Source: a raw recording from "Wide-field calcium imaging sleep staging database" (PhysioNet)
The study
A collection of GCaMP recordings from 12 mice at 16.81 Hz, in 10 s epochs that the authors scored as wake, NREM sleep, REM sleep or artefact. The name indicates a sleep-staging resource; no other purpose is given.

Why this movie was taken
It is one recording of many, of mouse Ms9, with no stated stimulus or treatment. This minute was picked to hold a change of scored state if there was one, not for what it shows, so it may be uneventful. The scores are NREM for 0-30 s and REM for 30-60 s. It is a single view of the whole dorsal cortex, front apparently up, as processed by the authors. GCaMP reports calcium; single cells are not resolved. Mid-grey is baseline, white +3.4%, black -3.4%; outside the brain is black. The whole-brain mean appears to have been removed, so shared slow waves are hidden and regions can look opposed. There are 504 frames over 60 s (about 8.4 per s), each the mean of 2, enlarged 4-fold. Contrast is fixed within this movie but differs between movies. Scale and exact genotype are not given, and no regions are labelled.
Question the movie can be used to ask: does the pattern of cortical calcium signal change during this minute, and if so when, where and how?

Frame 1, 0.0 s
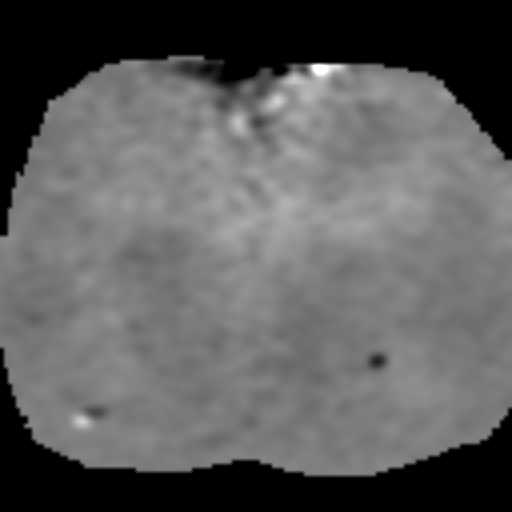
The whole dorsal cortex of mouse Ms9 is in view, with both hemispheres running from frontal and motor areas, apparently at the top, through somatosensory and medial association cortex to visual cortex at the back. Each point pools GCaMP calcium signal from many cells and their processes, so it reports local population activity, not single neurons. In NREM sleep, thalamocortical networks generally alternate between firing up states and silent down states, often as slow waves travelling across cortex. In REM, cholinergic drive rises, monoaminergic neurons fall quiet, and activity becomes more regionally varied. The scored NREM-to-REM change at 30 s lets us ask whether the regional balance of activity shifts.

The cortex is scored as NREM now, and regional differences are weak but already ordered from front to back. Medial frontal-to-central cortex is raised by about half a percent, with the central part mainly in one hemisphere, while paired posterior medial areas, probably retrosplenial and medial visual, are lower by a similar amount. In other mice, retrosplenial cortex is the least active dorsal region in NREM (PMC9653484), so this may be a typical NREM balance. Because the brain-wide mean appears to be removed, a shared up or down state would not show, so weak contrast does not mean a quiet cortex. The sharp extremes at the frontal midline edge and the small posterior spots are probably vessel, movement or window effects rather than neural activity.

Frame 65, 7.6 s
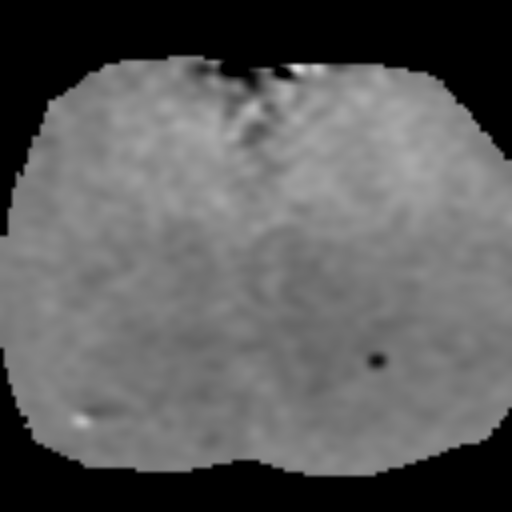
The regional balance of scored NREM relaxes and then partly returns. Frontal and central calcium, raised for the first few seconds, and posterior medial calcium, lowered at the same time, both move toward the brain-wide average, so the map is almost uniform at about 5-6 s. By 7.6 s calcium is modestly higher across frontal and probably motor cortex of both hemispheres, reaching further laterally than before. Central cortex, raised earlier, now sits near average, and posterior medial cortex, probably retrosplenial and visual, is again the lowest area. The rough bilateral match fits populations coupled through the corpus callosum and shared thalamic input, although slow haemodynamic contamination could look similar.

In other mice, NREM cortex swings between a posterior-high, sensorimotor-low pattern and its opposite (PMC9653484); this frontal-over-posterior balance resembles the opposite one. No travelling front is visible, and with the shared signal removed, lower posterior values may only mean less calcium than the brain-wide average. This is a small fluctuation, not evidence of a state change.

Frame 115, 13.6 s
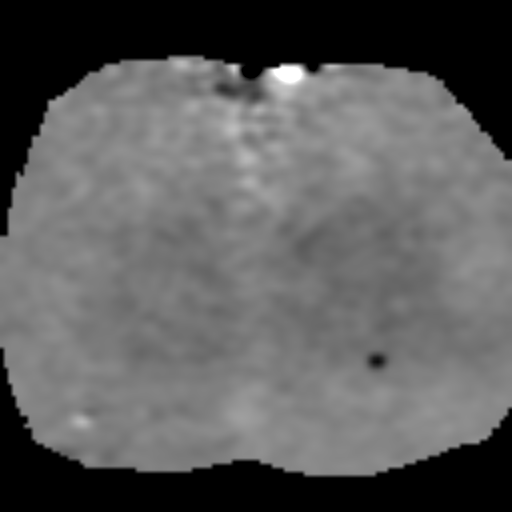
Frontal and central cortex separate during scored NREM, more clearly than before. The frontal rise first narrows to a patch beside the midline in one hemisphere, probably secondary motor cortex, which peaks at 8.6-9.3 s at about 1%, twice the level on the other side, and is nearly even with it by 10.2 s. Frontal calcium then climbs on both sides by 11-12.6 s, still more in that hemisphere, while paired central areas, probably somatosensory and parietal, drop together to about 0.5% below the brain-wide average at 12.0 s. The central areas almost recover at 13.1 s and are falling again by 13.6 s, as the frontal rise weakens.

The paired central areas move in step, which suggests callosal and thalamocortical coupling. Their dip lasts about 2 s, longer than a single down state usually does, so it is better read as a slow change in how active each network is than as one local slow wave. The strip between them stays near baseline, which could be retrosplenial cortex or signal from the overlying sagittal sinus. Recovery within seconds favours a fluctuation over a state change.

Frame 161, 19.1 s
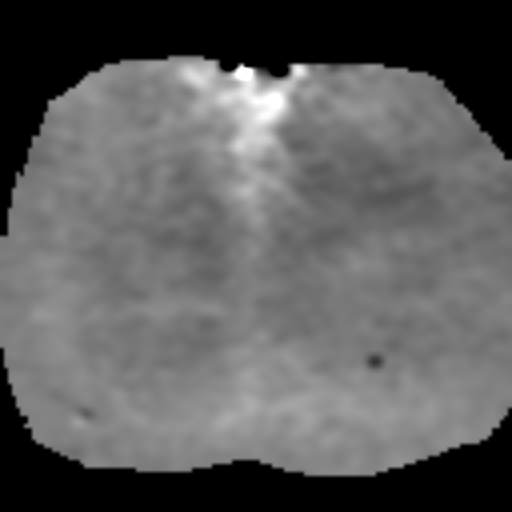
The paired central areas, probably somatosensory and parietal, repeatedly drop below the brain-wide average while the mouse is still scored NREM. The second dip deepens by 14.6 s, bottoms near 15.5 s at about 0.8% and is nearly over by 17.4 s; a third is already as deep by 19.1 s. Dips about 3.5 s apart and 2 s or more long are too slow to be single down states, so they more probably reflect a slow swing in the excitability of sensorimotor networks, kept matched by callosal coupling. Frontal cortex, probably motor, is raised during the second dip, chiefly in one hemisphere. There it stays high after the central areas recover and fades only at about 18 s.

The posterior cortex meanwhile climbs from its early low to average or slightly above. In other mice, NREM cortex swings between a posterior-high, sensorimotor-low pattern and its opposite (PMC9653484), and this mouse may be moving toward the first.

The frontal midline rises sharply from 18 s. The small posterior spots change at the same time, the bright part of one giving way to dark, as a fixed mark does when the brain shifts slightly. A small displacement, or altered blood volume along the sagittal sinus, is therefore at least as likely there as medial frontal activation.

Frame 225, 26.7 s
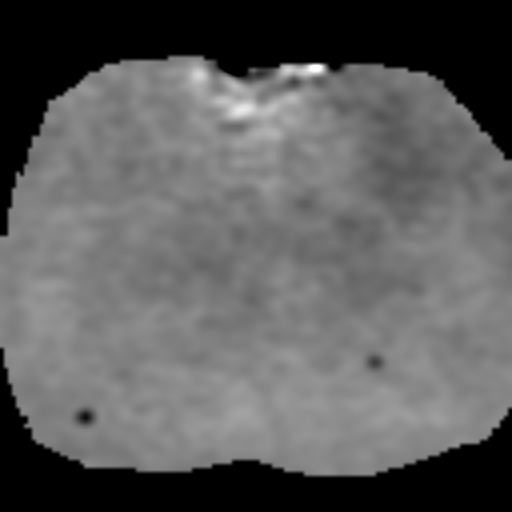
The frontal cortex loses its raised calcium about 8 s before scored REM, and the whole sensorimotor field becomes the low region. The central areas begin to recover from their 19.5 s dip, and frontal cortex rises once more in both hemispheres, to about 0.9% near 21 s in the more variable one. It then falls through the brain-wide average by 22-22.5 s and is low on both sides at 24.2 s, deepest in that hemisphere. By 26.7 s the other side's medial frontal cortex is above average again, while lateral frontal, probably motor, cortex stays about 0.75% low in the more affected hemisphere. The central areas weaken their deficit at 21.7-23 s but no longer return to average.

Posterior cortex, probably visual and retrosplenial, keeps rising and now sits slightly above average. In other mice the posterior-high, sensorimotor-low pattern becomes steadily more frequent over the 20 s before REM (PMC9653484). This shift may therefore be an early part of the transition, which need not begin at a 10 s scoring boundary, though it is weak and relative.

The frontal midline stays high through 25.4 s. A progressively darkening posterior spot points to a slow positional drift or local blood-volume change beneath this, so the midline signal is not safely neural.

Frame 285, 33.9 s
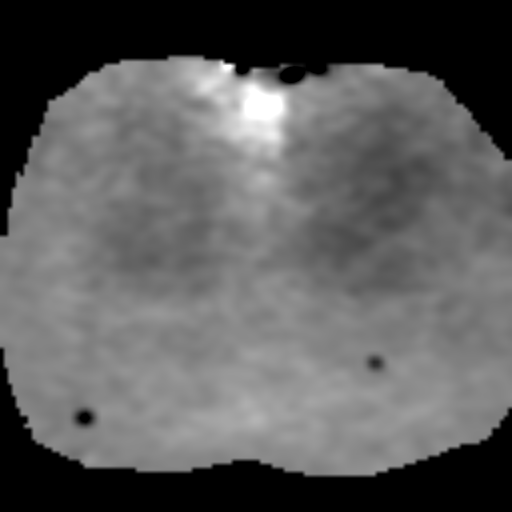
The central sensorimotor cortex of both hemispheres stays below the brain-wide average, and the new balance carries from scored NREM into scored REM without a step at 30 s. The deficit is continuous through this stretch, about 0.4-0.5% in one hemisphere and deepening from about 0.7% to 1% in the other, and is deepest at 33.9 s. In the more affected hemisphere it includes lateral frontal, probably motor, cortex; on the other side frontal cortex is at or above average, so the two hemispheres share the central part only. Posterior cortex remains slightly raised.

So sustained a deficit fits a slow change in neuromodulation or thalamic drive as REM begins. In other mice motor cortex is suppressed in REM while retrosplenial and visual cortex are more active (PMC9653484). The unseen shared signal could be rising everywhere, just less here. Blood is another possibility: in other mice somatosensory arterioles dilate through the NREM-to-REM transition (PMC7758068), and incompletely corrected absorption would lower fluorescence.

The frontal midline brightens at 29.1 s and again, more strongly, at 33.9 s, with a weaker strip extending back between the hemispheres. Added blood should dim rather than brighten it, so this would need less blood, overcorrection or a slight shift; medial frontal and cingulate neurons may contribute.

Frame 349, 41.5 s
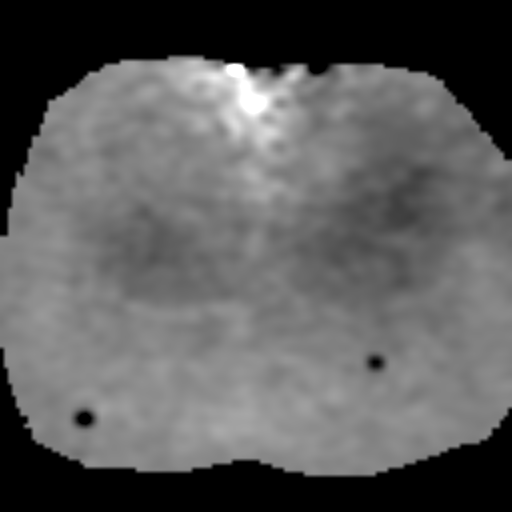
The sensorimotor cortex of both hemispheres drops further in scored REM, abruptly. Between about 34.1 and 34.5 s the paired central areas, probably somatosensory with adjoining motor cortex, fall by roughly 0.3-0.4% together, reach about 1.0% and 1.4% below the brain-wide average by 35-36 s, and then hold near that level. Frontal cortex beside them is spared in one hemisphere and slightly raised near the midline. In the more affected hemisphere lateral frontal cortex comes partway back at about 35 s, then sinks again by 39-41.5 s, so the low extends further laterally there. Posterior cortex stays raised, somewhat more than before.

Synchronous onset on both sides followed by 7 s of persistence fits a switch in network state better than separate slow waves. In sensorimotor cortex of other mice, parvalbumin interneurons are more active and pyramidal cells less active in REM than in slow-wave sleep (PMC8143210). Stronger inhibition, or weaker thalamic drive, could act here, but GCaMP alone cannot tell. A fall within half a second is faster than slow arteriole dilation, so blood volume alone is unlikely to explain this step.

The frontal midline stays high but breaks into finer bright and dark specks from 37.7 s, again suggesting vessels; medial frontal activity remains possible.

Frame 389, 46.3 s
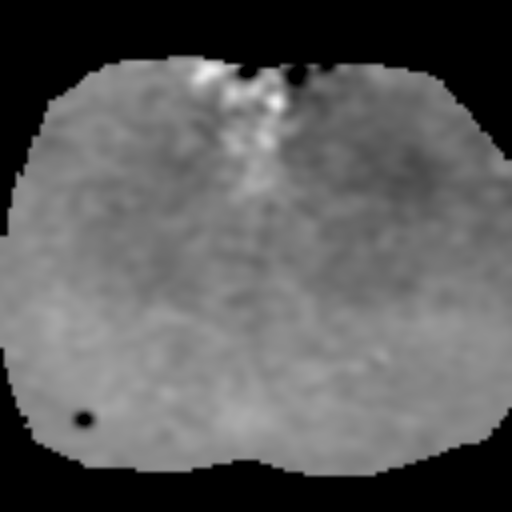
The sensorimotor deficit moves from central to frontal cortex within scored REM. The paired central areas recover from about 0.8% and 1.1% below the brain-wide average at 42.0 s to roughly 0.2-0.4% below by 44.5 s. Frontal cortex beside the midline, probably secondary motor, is raised on both sides at 43.1 s, and more in the less affected hemisphere. Between about 43.5 and 44.5 s frontal calcium then falls in both hemispheres by about 0.6%. By 46.3 s the low is deepest in lateral frontal, probably motor, cortex of the more affected hemisphere. Posterior cortex stays raised.

Near-simultaneous frontal loss on both sides, as central areas regain activity, suggests that the regional balance fluctuates within REM rather than locking into one pattern. Changing thalamic or neuromodulatory drive could shift which sensorimotor network is quieter; alternation between tonic and phasic REM is possible, but untestable without eye or muscle recordings.

The frontal midline loses more than half its excess over the same seconds. One posterior spot also fades from 43.7 s and vanishes with a jump at about 45.0 s; the other is already as dark as the display allows and could hide a change. A slight displacement may therefore contribute locally, although the frontal fall is complete before that jump.

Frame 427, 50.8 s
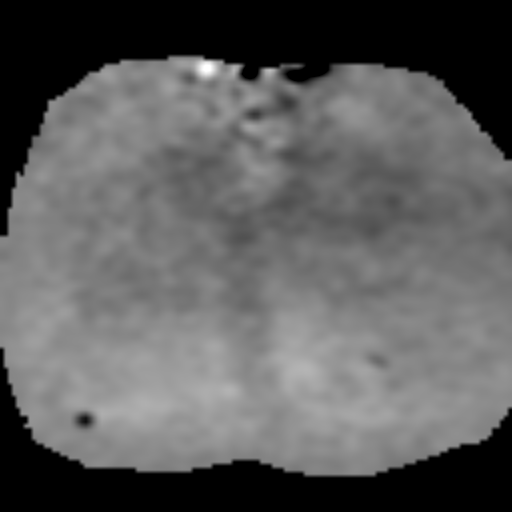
The posterior cortex gains on the sensorimotor cortex during scored REM, so the regional balance strengthens rather than drifting back. From about 48.2 s, paired areas on either side of the posterior midline, probably retrosplenial and medial visual cortex, climb together from about 0.6% to 1.1-1.3% above the brain-wide average by 49.6 s, then hold there. The strip between them rises little and stays lower, as expected over the sagittal sinus, so a matched rise in both hemispheres looks more neural than vascular. In other mice, retrosplenial and visual cortex dominate in REM, and occipital activity increases just after brainstem P-waves (PMC9653484); a burst of such drive could act here but was not recorded. With the mean removed, part of this rise could still mirror the frontal low.

Lateral frontal, probably motor, cortex stays low in the more affected hemisphere until 50.1 s. Frontal cortex nearer the midline there then climbs by nearly 1% in under a second and is slightly raised at 50.8 s, leaving the low in a band behind it. The posterior areas do not fall as it rises, so the two are not simply opposed.

The frontal midline has already dropped to near average at 47.4 s and fluctuates afterwards, so it does not follow the posterior rise.

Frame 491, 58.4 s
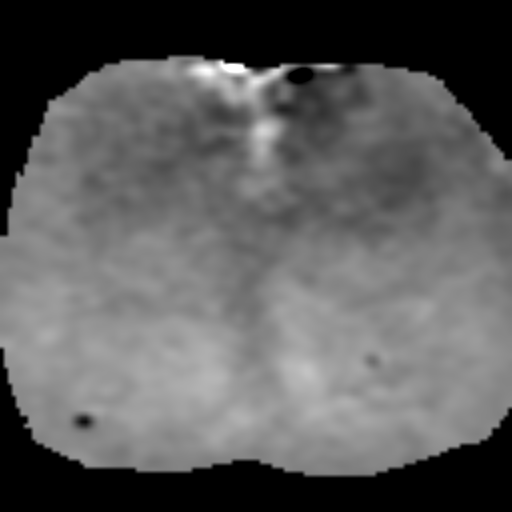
The frontal cortex of the more affected hemisphere activates locally within scored REM, then falls quiet quickly. The small rise at 50.8 s was not fleeting: a patch in probably secondary motor cortex grows, reaches about 0.8-0.9% above the brain-wide average at 53.3-55.7 s, collapses to near average by 56.3 s and is clearly low by 58 s. The mirror site in the opposite hemisphere stays below 0.3%, so shared drive alone cannot explain the patch; a local motor network, perhaps engaged in phasic REM, might, but no muscle or eye signal tests this. The fall, in contrast, is shared: frontal calcium drops in both hemispheres from 55.9 s.

Paired posterior medial areas, probably retrosplenial and visual, stay about 1% raised while this frontal patch rises and falls. Their gain is therefore not simply the mirror of a frontal low, though mean removal still makes it relative. Central cortex of the less affected hemisphere returns to average or slightly above by 57 s; the other side recovers only briefly and is low again at 58.4 s. The deficit is then mainly frontal on both sides, as at 46.3 s. The posterior-over-sensorimotor balance, begun before 30 s, thus outlasts shifting frontal activity. The frontal midline changes texture too erratically to read as neural activity.

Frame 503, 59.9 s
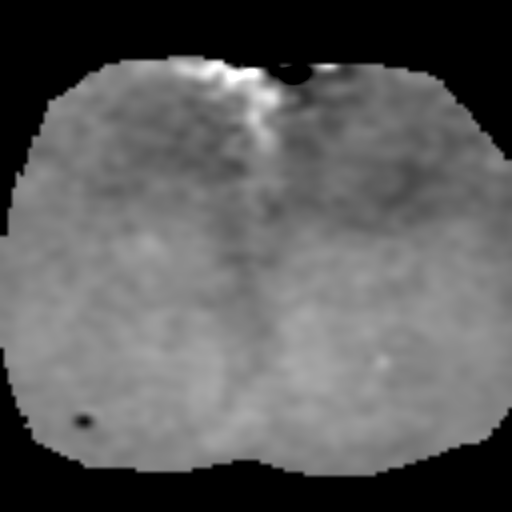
The frontal cortex of both hemispheres remains below the brain-wide average to the end of scored REM, while the central deficit persists in one hemisphere only. The frontal low is deepest at about 58.8 s, chiefly in the more affected hemisphere, where probable secondary motor cortex is about 1.1% down. That site lifts to about 0.7% down near 59.2 s and falls back by 59.9 s. This is a brief easing of a deficit, not a new activation, although the site matches the earlier patch. Central cortex of the less affected hemisphere is at or above average. Paired posterior medial areas stay raised but less distinctly.

Over the minute, a fluctuating frontal-central pattern gave way before 30 s to a lasting posterior-over-sensorimotor balance. Altered thalamic or neuromodulatory drive with REM onset is a plausible cause, but one transition with the mean removed cannot prove it.

The changeable posterior spot loses its last dark trace and turns bright within about 0.4 s, by 58.8 s. This is too abrupt for a slow blood-volume change; slight movement or an optical effect is likelier, even though the other spot is steady.

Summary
Thalamocortical and callosal connections link neuronal populations across the dorsal cortex, and neuromodulators shift their activity between sleep states. GCaMP here shows each region's calcium relative to an apparent brain-wide mean, so activity shared by all regions is hidden.

In early scored NREM, frontal and at first central cortex were raised and posterior medial cortex, probably retrosplenial and visual, was low. Paired central areas, probably somatosensory and parietal, then dipped together at about 12.0, 15.5 and 19.5 s, while posterior calcium climbed steadily. From about 18 s the central areas no longer returned to average. Frontal cortex stayed raised at intervals until about 21 s, then fell below average by 22.5 s. The sensorimotor deficit crossed the scored REM boundary at 30 s without a step.

Within REM, central calcium fell abruptly in both hemispheres at about 34.3 s and held until 42 s; the low then moved to frontal cortex by 44.5 s. Paired posterior medial areas rose from about 48.2 to 49.6 s and stayed high. A one-sided frontal patch grew from 50.5 s, peaked at 53-56 s and collapsed by 56.3 s. Altered neuromodulatory or thalamic drive is a plausible cause, but was not measured.

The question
Partly answered. The regional pattern does change, from a weak frontal-over-posterior balance (0.0 s) through central dips to a lasting posterior-over-sensorimotor balance. The shift begins at about 12-22 s, well before the scored boundary, and is clear in both hemispheres at 33.9 s. It continues to change within REM: posterior medial areas stand out from 49.6 s, and by 59.9 s central cortex has recovered in one hemisphere while frontal cortex stays low on both sides.

Another NREM-to-REM recording of this mouse shows nearly the same map in its first 10 s of scored REM, and two other mice show raised posterior with lowered frontal or central cortex in REM, one of them partly so already in NREM. A NREM-to-wake recording of this mouse shows no comparable central deficit. The association with REM is therefore not unique to this minute. It is not fixed either: in that other recording the central deficit disappears after 10 s although REM is still scored.

The movie cannot show whether sensorimotor activity truly fell or merely rose less than elsewhere. Nor can transitions scored in 10 s epochs show that REM onset caused the change. Blood volume rises in somatosensory cortex in REM in other mice (PMC7758068), so incomplete correction could deepen the central deficit. Frontal midline changes may not be neural: they run opposite to the central signal, and small spots suggest slight displacement.

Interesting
1. The regional shift precedes scored REM by roughly 8-18 s, in stages: repeated central dips, rising posterior calcium, then frontal loss at 21-22.5 s. In other mice such a pattern grows over the 20 s before REM (PMC9653484). Confidence is moderate for the order here, low for its generality. Align many transitions to EEG theta and EMG tone, keeping the global signal and comparing with NREM periods that do not lead to REM.

2. One hemisphere has the deeper deficit and alone shows the clear frontal patch at 50.5-56 s. Local motor networks may engage independently in REM, perhaps with twitches. However, that hemisphere's frontal signal also swings more widely in three other recordings of this mouse, including the NREM-to-wake one, so uneven expression, window or illumination probably contributes to the general asymmetry. The patch itself is harder to explain this way. Record whisker, eye and muscle activity.

3. Paired posterior medial areas stay raised while frontal activity rises and falls, so they are not simply its mirror. This could be sustained retrosplenial engagement in REM. Confidence is moderate for the pattern, low for the mechanism. Test with haemodynamic-corrected signal without mean removal, and with local electrodes or two-photon imaging.

